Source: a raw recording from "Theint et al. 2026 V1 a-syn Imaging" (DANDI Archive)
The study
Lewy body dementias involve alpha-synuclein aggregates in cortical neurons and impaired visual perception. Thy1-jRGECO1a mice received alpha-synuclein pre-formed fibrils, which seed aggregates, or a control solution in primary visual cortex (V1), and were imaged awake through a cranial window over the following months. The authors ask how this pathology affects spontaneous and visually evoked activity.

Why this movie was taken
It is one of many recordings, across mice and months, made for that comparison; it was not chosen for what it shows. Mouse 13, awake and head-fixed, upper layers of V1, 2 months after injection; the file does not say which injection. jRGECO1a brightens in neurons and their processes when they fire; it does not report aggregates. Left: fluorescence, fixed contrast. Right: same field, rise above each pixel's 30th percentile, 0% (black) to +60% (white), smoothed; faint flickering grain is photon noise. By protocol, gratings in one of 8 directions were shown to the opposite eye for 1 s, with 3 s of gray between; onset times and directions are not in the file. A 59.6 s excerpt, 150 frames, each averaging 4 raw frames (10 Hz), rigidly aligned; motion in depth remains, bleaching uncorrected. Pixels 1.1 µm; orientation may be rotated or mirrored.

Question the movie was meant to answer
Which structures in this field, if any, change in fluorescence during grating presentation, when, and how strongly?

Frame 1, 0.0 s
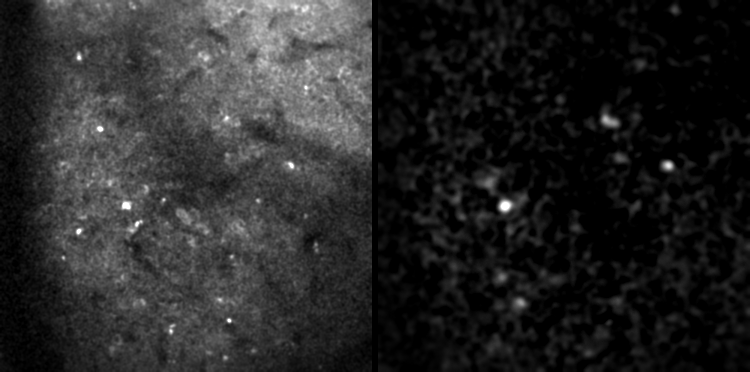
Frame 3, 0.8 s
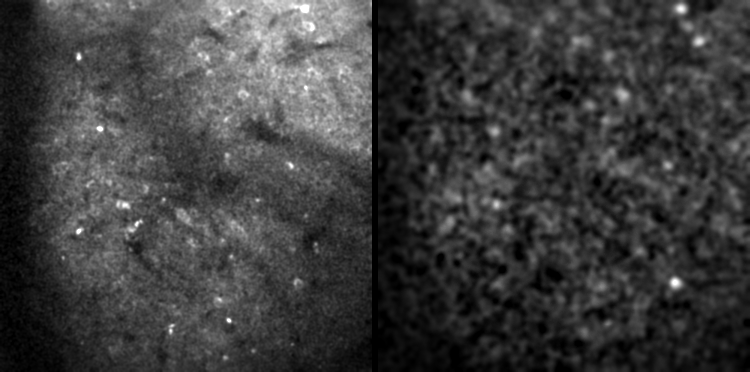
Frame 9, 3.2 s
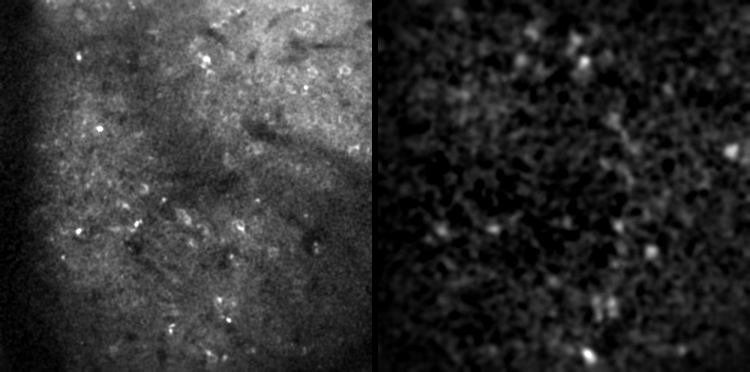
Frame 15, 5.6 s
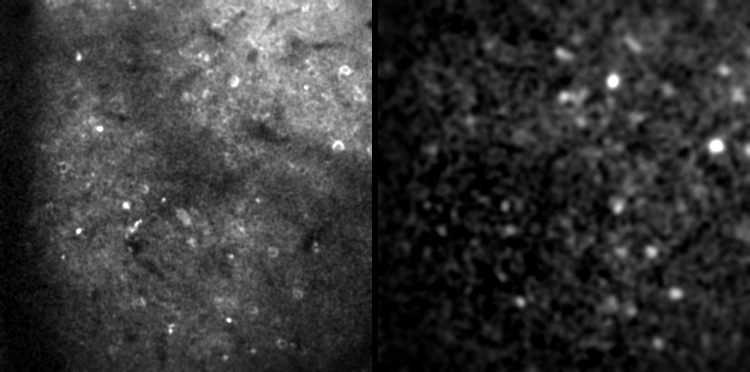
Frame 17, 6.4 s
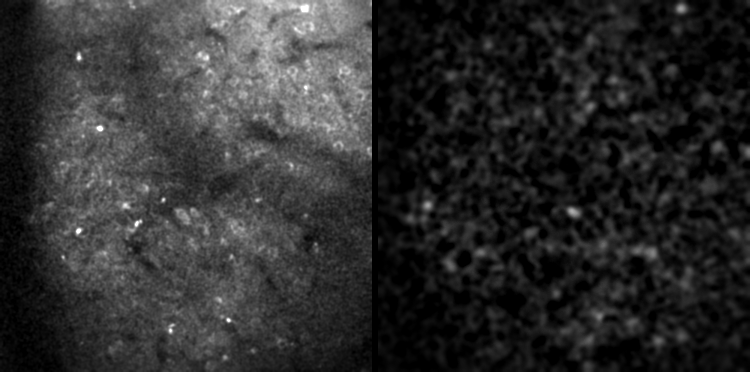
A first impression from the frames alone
A small cell or process signals repeatedly at high amplitude throughout the minute. Seen: the same compact site is raised in about 14 episodes and clips the scale at 0.0, 5.2, 17.2-17.6, 37.2-38.0 and 45.6 s, again strong at 52.4 and 56.0 s, often for a second or more. Most neurons here brighten once or twice. Its half-maximum width is about 7 µm, roughly half a ring-shaped soma. Established: spike bursts raise jRGECO1a signal and it decays over several hundred ms. Inference: a hyperactive cell cut near its cap, a small cell or a thick dendrite with local calcium events. Surroundings look the same at high and low signal, which favours calcium over focus. No link to pathology can be made, because the injection is unknown.

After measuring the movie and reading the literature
One very active nerve cell, not a unique one
A small bright body in mouse visual cortex, probably one nerve cell, brightened about 17 times in a minute, the most of 189 spots in its field, but three of the 1,122 spots measured in six recordings matched or beat it.

Neurons in visual cortex differ widely in how often they fire. The question is whether this body is really active, and whether it is exceptional.

What cannot be tested comes first: the injection, the stimulus times, true depth, the full session and the same cell in later months are unavailable. Nothing here bears on cause or disease.

The activity is real. The site brightens about 17 times in 59.6 s by a strict count and 16-22 by others, at the times the first reader gave. Noise alone gives no such events. Residual shift is at most 0.2 px, and motion and focus proxies explain no more than shifted controls (p=0.10). One measurement goes against the simplest reading: its centre moves about 0.4 px as it brightens, even without clipping, so the active part is about 1 µm to the right of the dim part. Nearby spots stay put, so this suggests uneven resting brightness or two overlapping structures rather than tissue motion. The active part is 8-10 µm wide, wider than reported. I infer a neuron body; a dendrite is not excluded.

It is rare but not unique. It ranks first of 189 sites in its field, just ahead of one with 15 events. Across six movies, 4 of 1,122 sites reach 17 events, this one included, and 20 reach 14. The comparison is imperfect, because the other movies carry a strong grating rhythm and clipping differs between them. 'Most active in its field' holds; 'hyperactive' is not supported.

The cell also shares fluctuations with neuropil above and to the left, in both halves of the clip (r=0.52 and 0.49), so the reader's 'surroundings look the same' holds only by eye: that patch differs by about 4% between high and low frames. But 8 of 25 active sites show significant local coupling, and such correlation is known in V1 (PMC5519560).

At 4.0 s, block power here is 1.9%, no more than at neighbouring frequencies, against 10-37% in all five other movies. The cell's own 3.9 s peak is not significant (p=0.11-0.14). The patch shows no clear grating rhythm either.

Processing: averaging four raw frames merges fast events and could lower the count; rigid alignment cannot create events confined to one body; clipping lowers amplitude; the 60 s excerpt limits any statement about rate. None would produce the finding, but the excerpt could have caught an unusually active minute.

The observation is confirmed. The calcium reading is supported, the hyperactive reading is not. As a finding it is ordinary in kind. The absent field-wide response in this one recording deserves more attention than the cell.

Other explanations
1. Focus or tissue motion: about 4%. For: the centre shift and weak focus correlations. Against: checks. True depth is unknown, no z-stack.
2. Two overlapping structures, a steady bright one and an active one about 1 µm to the right: about 25%, compatible with the best explanation. For: a check. A soma lit unevenly at rest would look the same.
3. Thick dendrite with local events: about 12%. Against: 8-10 µm active width both ways. Not decided.
4. Photon noise or display clipping: below 1%. Noise gives no strict events; clipping hides amplitude and shifts the centre but makes no events.
5. Grating-locked response: about 25%, compatible with the best explanation. For: strongest period 3.9 s, early intervals 3.2-4.4 s. Against: p=0.14 and p=0.11; no field-wide 4 s rhythm. Not shown.
6. Pathological hyperactivity: about 5%, not testable; injection unknown, aggregates not imaged.
7. Interneuron: no marker, cannot tell.

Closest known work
Nearest, opened: PMC5519560, mouse V1 neuropil patches and cell-to-neuropil noise correlations, stronger than mean cell-to-cell. Same: a cell sharing fluctuations with neuropil under gratings. Differs: OGB/GCaMP6s, population statistics. What is left as new: only this individual example.
PMC8643497 (opened): raised spontaneous activity of layer 2/3 somatosensory neurons after striatal fibrils; known treatment, group data. Cannot be linked to this cell.
PMC6181368 (opened): Thy1-jRGECO1a in V1, half-decay about 110-180 ms in anesthetized mice; makes 1-2 s events more likely sustained firing than slow indicator decay.
PMC6557841 (opened): V1 neurons differ in coupling to the network.
PMC5639933 (abstract only): heavy-tailed firing rates across neurons and brain areas.

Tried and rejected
Stimulus locking: not significant. Predicting onsets from other sessions: their phases differ (1.73 s in one, 3.6-0.2 s in four), so no prediction; the cell and patch share a phase near 2.0 s, but are not independent. The patch alone has equal or larger peaks at 3.05 and 3.25 s. Matching across months: failed. Special neuropil coupling: rejected, since 8 of 25 active sites tested beat every shifted control, 5 of 9 in this movie. Bleed from the bright body into the patch: unlikely by inference, as the patch is off-centre. Full session, z-stack, stimulus log, injection identity: not available.

